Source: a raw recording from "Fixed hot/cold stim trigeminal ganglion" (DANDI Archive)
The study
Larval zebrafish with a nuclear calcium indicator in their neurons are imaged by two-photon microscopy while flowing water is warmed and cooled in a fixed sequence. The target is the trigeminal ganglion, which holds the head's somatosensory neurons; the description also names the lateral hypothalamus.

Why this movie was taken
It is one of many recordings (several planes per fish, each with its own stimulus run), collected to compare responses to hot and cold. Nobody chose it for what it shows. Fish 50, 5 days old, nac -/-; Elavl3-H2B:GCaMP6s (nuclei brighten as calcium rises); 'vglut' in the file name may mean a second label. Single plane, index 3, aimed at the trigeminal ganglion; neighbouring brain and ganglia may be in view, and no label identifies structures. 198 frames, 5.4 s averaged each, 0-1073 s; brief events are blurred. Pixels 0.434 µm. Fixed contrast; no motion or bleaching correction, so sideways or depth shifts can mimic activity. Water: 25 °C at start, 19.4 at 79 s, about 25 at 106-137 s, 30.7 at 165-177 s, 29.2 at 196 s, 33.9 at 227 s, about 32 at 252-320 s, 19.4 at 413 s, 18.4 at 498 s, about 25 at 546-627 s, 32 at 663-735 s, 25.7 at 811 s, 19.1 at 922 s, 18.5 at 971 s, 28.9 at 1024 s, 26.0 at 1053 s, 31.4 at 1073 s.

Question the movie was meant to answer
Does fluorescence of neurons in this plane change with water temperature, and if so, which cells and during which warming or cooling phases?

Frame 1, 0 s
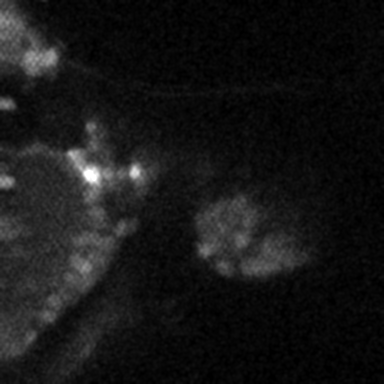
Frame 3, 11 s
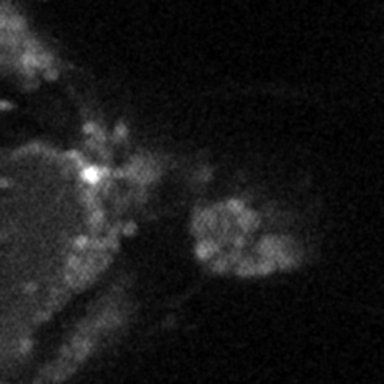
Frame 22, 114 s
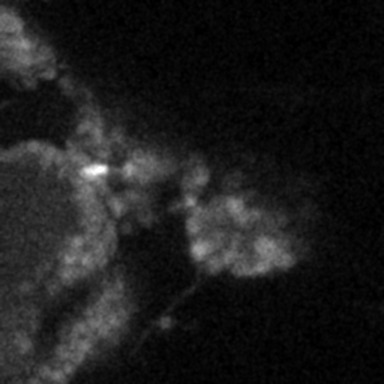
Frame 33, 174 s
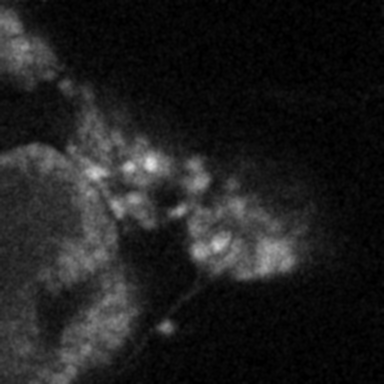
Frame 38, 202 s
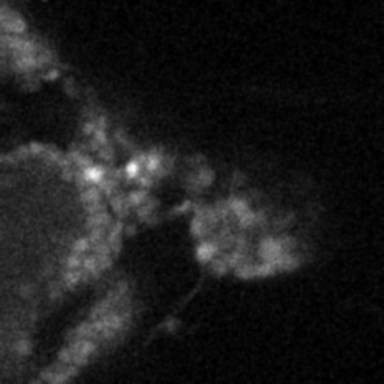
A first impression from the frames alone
The inner heat-responsive band neuron may already be active when recording starts. Seen: a bright spot at 0 s has become a dim patch by 11 s. It lies close to where the inner band neuron is bright in later warm periods, and nearly where a spot reappears at 1073 s. At 87 and 425 s the tissue outlines resemble those at 0 s, yet only a dim patch is there, so depth alone does not easily explain the spot. This weakens the early note that it simply left the plane. Inference: residual activity from something before frame 1, such as a preceding stimulus run ending warm as this one does, or a response to laser or scan onset. Decay over several seconds is plausible for a nuclear indicator.

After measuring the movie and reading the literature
Opening flash best matches a neighbouring cell
A spot that is bright in the first seconds of the recording probably reflects real activity, but it best matches what looks like a second nucleus beside the heat-responsive one, which flashes three times later in the same run in water at 22-25 °C and may also join in during fast warming.

The first reader saw a spot bright at 0 s and gone by 11 s, and proposed that the heat-responsive inner band neuron was already active. The spot is real and is probably activity. The named cell is probably not its source. No z-stack, raw single frames or record of the preceding minutes was available to settle either point.

The field slides in depth, fastest at the start. With the band masked out, frame 1 resembles frames 17, 18 and 79 most (r 0.964-0.970, against 0.976-0.978 between those frames). They reach only 66-76 at the site, against 197 in frame 1. Depth alone is therefore a poor explanation, as the reader argued, although frame 1 may be slightly deeper than any comparison frame. Each frame averages 13 raw frames over 5.4 s during this drift, then is smoothed, so a brief crossing of a bright deeper nucleus could still contribute.

The identity changes the reading. In 68 warm frames the heat cell sits at y 162-168; the opening spot sits at 171.8. The site also flashes at 526-537, 840-856 and 883-889 s, with water at 22-25 °C, at y 169-170. With no shift allowed, none of 69 warm frames resembles frame 1 as well as the worst of seven flash frames; under a second alignment the best warm frame only ties with it. The same test sorts 65 of 69 warm frames and 7 of 7 flash frames correctly.

Some measurements speak against a clean split. Frames 39-41 and 120, and 198 by the second alignment, are warm yet look like the flashes. The second nucleus may therefore also fire during fast warming, or the heat cell may look different at deep focus. Frame 1 is 1.6 px beyond the flash range by one alignment and is displaced sideways from both groups. Two nuclei are favoured because frames at similar depth (149 and 156) still differ by about 5 px, or 2 µm.

The cause of the opening event is untested. Residual warmth acting on the second nucleus cannot be excluded, since the run ends in fast warming. Nor can an onset effect on this cell. A general onset response is not supported: counts of unusually bright cells in frame 1 are ordinary in six of six movies. Focus is unsettled at the start in five movies but not in plane 0; water settling and stage stepping are both possible.

The record says nothing on this and no source paper was found. Spontaneous transients in larval zebrafish trigeminal neurons are already described (PMC10423815). The practical lesson is modest: a region drawn over this site may mix two nuclei and credit the heat cell with activity near 25 °C.

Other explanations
1) Residual warmth-driven activity from the preceding run. (a) In the heat cell, as the first reader proposed: about 8%. Against: position and shape; frame 3, near the depth of frame 69 where that cell showed at 120, has 83; the cell falls from 125 (frame 149) to 86 (frame 152) as water drops below 26 °C. Caveat: frame 1 itself may lie too deep to show this cell. (b) In the neighbour: about 10%. For: flash-like shape in a few fast-warming frames, including a mixture in frame 198 at the warm end of the run; focus is unsettled at the start in 5 of 6 movies and stable in plane 0. Against: water is already at 25.0 °C at 0 s, and the gap is unrecorded.
2) Neighbour driven by scan, laser or flow onset: about 10%. For: timing; planes 1 and 2 have cells fading over frames 1-3. Against: count of bright cells in frame 1 is ordinary in 6 of 6 movies (fraction of frames at least as high 0.85, 0.86, 0.33, 0.65, 0.67, 0.39); 3 later flashes have no onset. One event cannot exclude it.
3) Constitutively bright nucleus crossing the plane during the opening drift: about 15-18%. For: drift is real and frame 1 is the extreme (PC1 -0.34). Against: frames 17, 18, 79 reach -0.32 with no trace; the site flashes at other depths (-0.15 to +0.04).
4) Noise or saturation: very unlikely; nucleus-sized, below saturation, still raised in frame 2.

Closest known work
PMC10423815 (passages opened), the nearest: larval zebrafish, 'strong spontaneous calcium transients in many recordings of trigeminal afferent neurons', source unclear. Same: unprompted flashes in head sensory neurons. Different: mechanical and sound stimuli, no temperature ramp, no start-of-recording event. Left as new: only that one such cell may overlap a heat-driven one here, which is a technical point. 
PMC9522796 (passages opened): spontaneous activity in neonatal mouse trigeminal ganglion ex vivo at 25 °C; different species and preparation. 
PMC6173758 (abstract in search only): spontaneous spiking of zebrafish lateral-line afferents. The identity of the present cell (trigeminal or other ganglion) is not established.

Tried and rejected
Depth alone: whole-field correlation and principal components do not reproduce the spot. General start effect: two counting criteria in six movies; frame 1 is ordinary by count, though in the main movie its largest excess is rare (1% and 4%). Same cell in planes 0-2: one weak ambiguous excess. Consistent tuning to 22-25 °C: rejected, since 11-55 s shows no flash and, by ganglion alignment, nor does 546-627 s apart from a non-matching amplitude of 32 in frame 109. Aligning on the left spot instead, frames 102-107 (546-574 s) give amplitudes of 33-81 with partial resemblance (0.51-0.68), which may be misalignment and was not resolved. The flash template in a check came from one event; a check repeats the test across three. A first script failed on an import.

